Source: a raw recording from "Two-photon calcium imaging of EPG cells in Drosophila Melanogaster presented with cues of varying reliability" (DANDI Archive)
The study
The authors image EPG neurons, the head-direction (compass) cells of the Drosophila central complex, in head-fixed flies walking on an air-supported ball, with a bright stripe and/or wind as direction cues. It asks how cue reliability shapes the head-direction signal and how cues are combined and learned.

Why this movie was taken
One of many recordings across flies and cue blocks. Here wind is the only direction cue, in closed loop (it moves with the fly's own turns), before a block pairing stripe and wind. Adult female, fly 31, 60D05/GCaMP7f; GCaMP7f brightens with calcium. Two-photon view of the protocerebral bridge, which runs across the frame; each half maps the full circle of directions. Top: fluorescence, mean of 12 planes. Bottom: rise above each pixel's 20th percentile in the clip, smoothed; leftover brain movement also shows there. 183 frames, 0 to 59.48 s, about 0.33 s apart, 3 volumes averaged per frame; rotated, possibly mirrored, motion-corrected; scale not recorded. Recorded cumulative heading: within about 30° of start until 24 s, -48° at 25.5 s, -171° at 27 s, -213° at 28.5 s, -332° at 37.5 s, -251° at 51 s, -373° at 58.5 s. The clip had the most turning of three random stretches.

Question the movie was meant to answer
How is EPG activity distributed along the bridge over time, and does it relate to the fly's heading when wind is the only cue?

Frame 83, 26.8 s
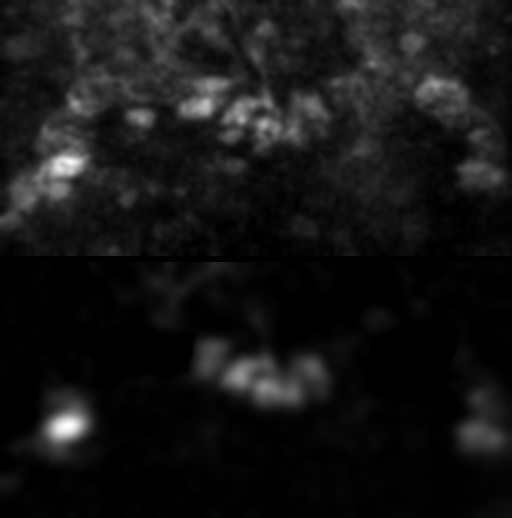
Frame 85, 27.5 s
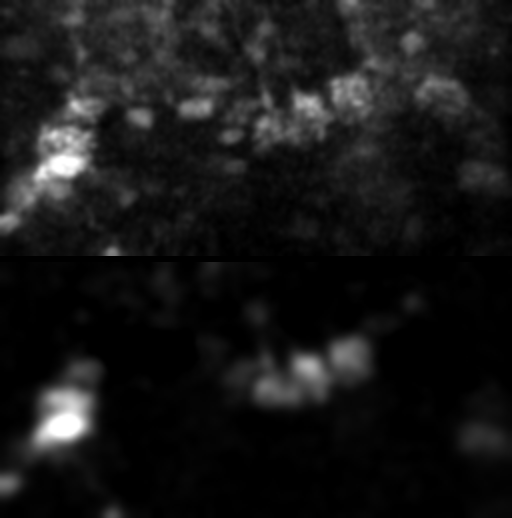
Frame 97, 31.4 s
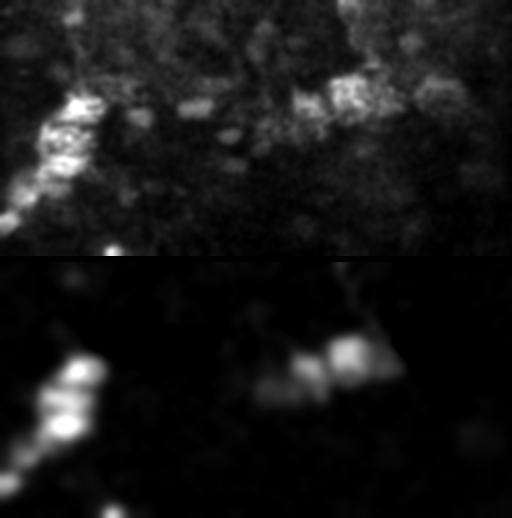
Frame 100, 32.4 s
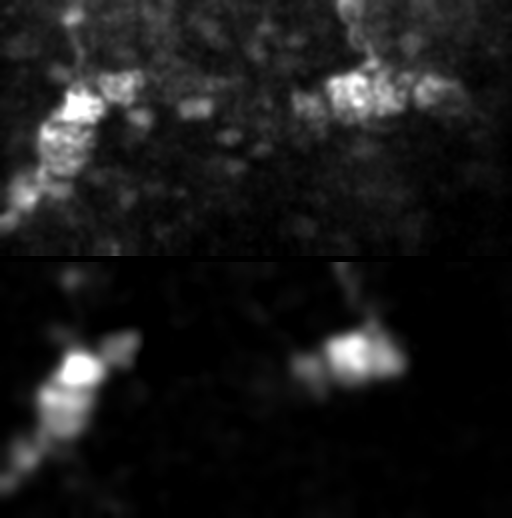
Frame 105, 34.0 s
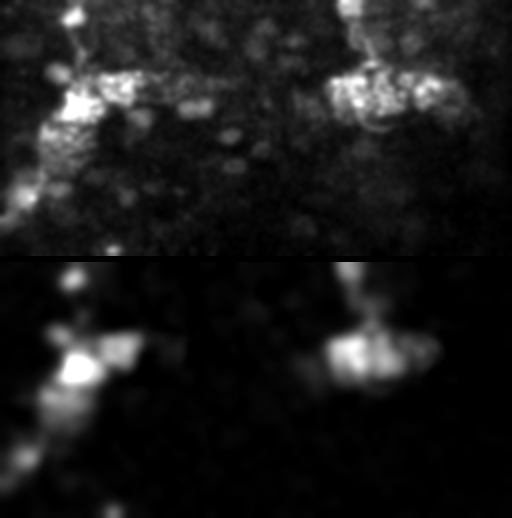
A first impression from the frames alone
The compass under-rotates during one fast turn, carries the error for over 20 s, then recovers. Seen: by 26.8-27.5 s the bump has wrapped round the map ends but has moved less than the recorded heading (-48° to -171° in 1.5 s). It holds a position short of the predicted one while heading is nearly still (-213° to -219°), so GCaMP7f delay alone cannot explain the gap. By about 54-57 s the original offset is roughly restored. Inference: turning input saturated or the gain was below one, and a later process removed the error. The cause of the correction is open, because wind and self-motion change together. The size of the lag depends on how unequally bright glomeruli are weighted.

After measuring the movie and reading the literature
Fly compass falls short on one fast turn
In one clip of one fly with only wind as a guide, the brain activity marking heading moved too little during one fast turn, stayed roughly 60 degrees off for about 20 seconds, then drifted back most of the way, for reasons that were not tested.

Three tests that the causal claim needs could not be run: full-rate heading for this turn, other wind-only trials, and a no-wind or shifted-wind control. What follows is therefore one turn (1 of 1) in one fly.

Seen. The compass bump, read from sixteen glomeruli, followed heading within about 10° SD for the first 24 s, with no measurable delay. Between 25.5 and 28.5 s heading turned 165° but the bump about 99°. The error changed by -67° in 3 s, against an SD of 16.7° and a maximum of 41° before the turn. The bump then sat still for 3 s, so indicator delay cannot explain it. Error was about -73° at 27-31.5 s, -58° at 33-46.5 s and -15° at 54-58.5 s. Both bridge halves agree, and sign and persistence survive leave-one-out and jitter. Size does not: it ranges from about 30° to over 100° with weighting, and a dF/F fit leaves -34° at the end. Matched headings show the bump 59° apart at 40.5 and 55.5 s, which excludes a fixed distorted map as sole cause.

Could processing make it? Averaging three volumes blurs 0.33 s, far below 20 s. The mean of 12 planes and clip-based baselines change glomerular weights and so the size. Depth drift is not visible in a plane average, but would have to shift both half-bridge maps coherently along the ring. The clip was picked for most turning, which favours large errors, and headings every 1.5 s hide peak speed.

Untested: cause. Saturation is one reading. Gain was below that of earlier small turns at zero lag (0.60 against 1.09), but the contrast shrinks with lag or raw weighting. Counts elsewhere do not support a rule: of 21 other fast turns the bump fell short in 10, overshot in 7 and matched in 4; in the same fly with stripe and wind it fell short in 0 of 8. Nor is return special: 4 of 4 sustained excursions elsewhere came back within the clip. Active correction is not shown. In the ramp the bump moved beyond the turns, but my earlier asymmetric-gain account was circular, and gain at 33-46.5 s was about symmetric. My earlier point that wind failed to reset at familiar directions is weak, because these were at the edge of those sampled. The stable offset before the turn and the near return favour some anchor. Tracking slip stays open.

The nearest opened paper (PMC5440168) describes drift and larger shifts of this bump in darkness, and the source paper summarises offset instability by block. What is left is one clear example under wind: a known kind of event, with cause unresolved.

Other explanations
1. Saturated turning input, then active wind re-anchoring: about 12%. Needs a gain-versus-speed curve and a wind-shift or no-wind control; neither can be run here. For: the fast-turn gain (0.60) was below earlier small-turn gain in that direction (1.09) at zero lag; near return. Against: at 0.3 s lag earlier gain was 0.87, and with raw weighting 0.99 versus 0.78, so the contrast is smaller; fly 31 with stripe and wind fell short on 0 of 8 fast turns, though that is another cue condition. The 82°/s mean lies below the 120-150°/s bin in which EPG bumps were registered, but peak speed is unknown.
2. Ball-tracking error or slip: about 12%. Needs full-rate tracking, unavailable. Tracking also drives the wind, so wind would carry the same error; the return would be coincidence. Not excluded.
3. Wind-tube lag: about 3%. About 0.4 s for 120°.
4. Uneven weighting or a fixed distorted map: about 5% as sole cause. Alters size; matched headings and jitter argue against it.
5. Slow learning of a new wind map: about 5%. Paper gives minutes, and it would not obviously restore the old offset.
Remaining few per cent: unknown.

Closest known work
Nearest opened: PMC5440168 (Turner-Evans 2017, passages): same neurons, bump tracks heading in darkness with some drift and larger low-frequency shifts. Differs: darkness, no wind. Left as new: only one example under closed-loop wind, with a step at one turn and a later return.
PMC12321575 (opened): same data; offset variability by block, not by turn.
PMC9286743 (model, passages opened): integration error, side bias and velocity-dependent gain, corrected when vision returns; cites fly PVA-heading correlations of 0.3-0.95 in darkness. Differs: model and vision.
PMC10060160 (abstract only): mouse head-direction drift and reorientation.
Seelig and Jayaraman 2015: tried as PMC4704792, not available; known only through the above.

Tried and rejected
- Delay as cause: rejected (zero best lag, 3 s plateau).
- Fixed distorted map as sole cause: rejected.
- One glomerulus or one half: rejected.
- Asymmetric gain as a demonstrated cause of recovery: withdrawn; circular, and about symmetric at 33-46.5 s.
- Failed reset at familiar wind: downgraded; those directions were at the sampled edge.
- Under-rotation as a general rule: not supported, 10 short, 7 over, 4 matched of 21 other turns. Fly 31 two-cue and fly 41 pre-pairing have unreliable unwrapping (vector strength about 0.1 or less, frame steps over 100°), so even these counts are approximate.
- Seelig and Jayaraman 2015 unavailable.

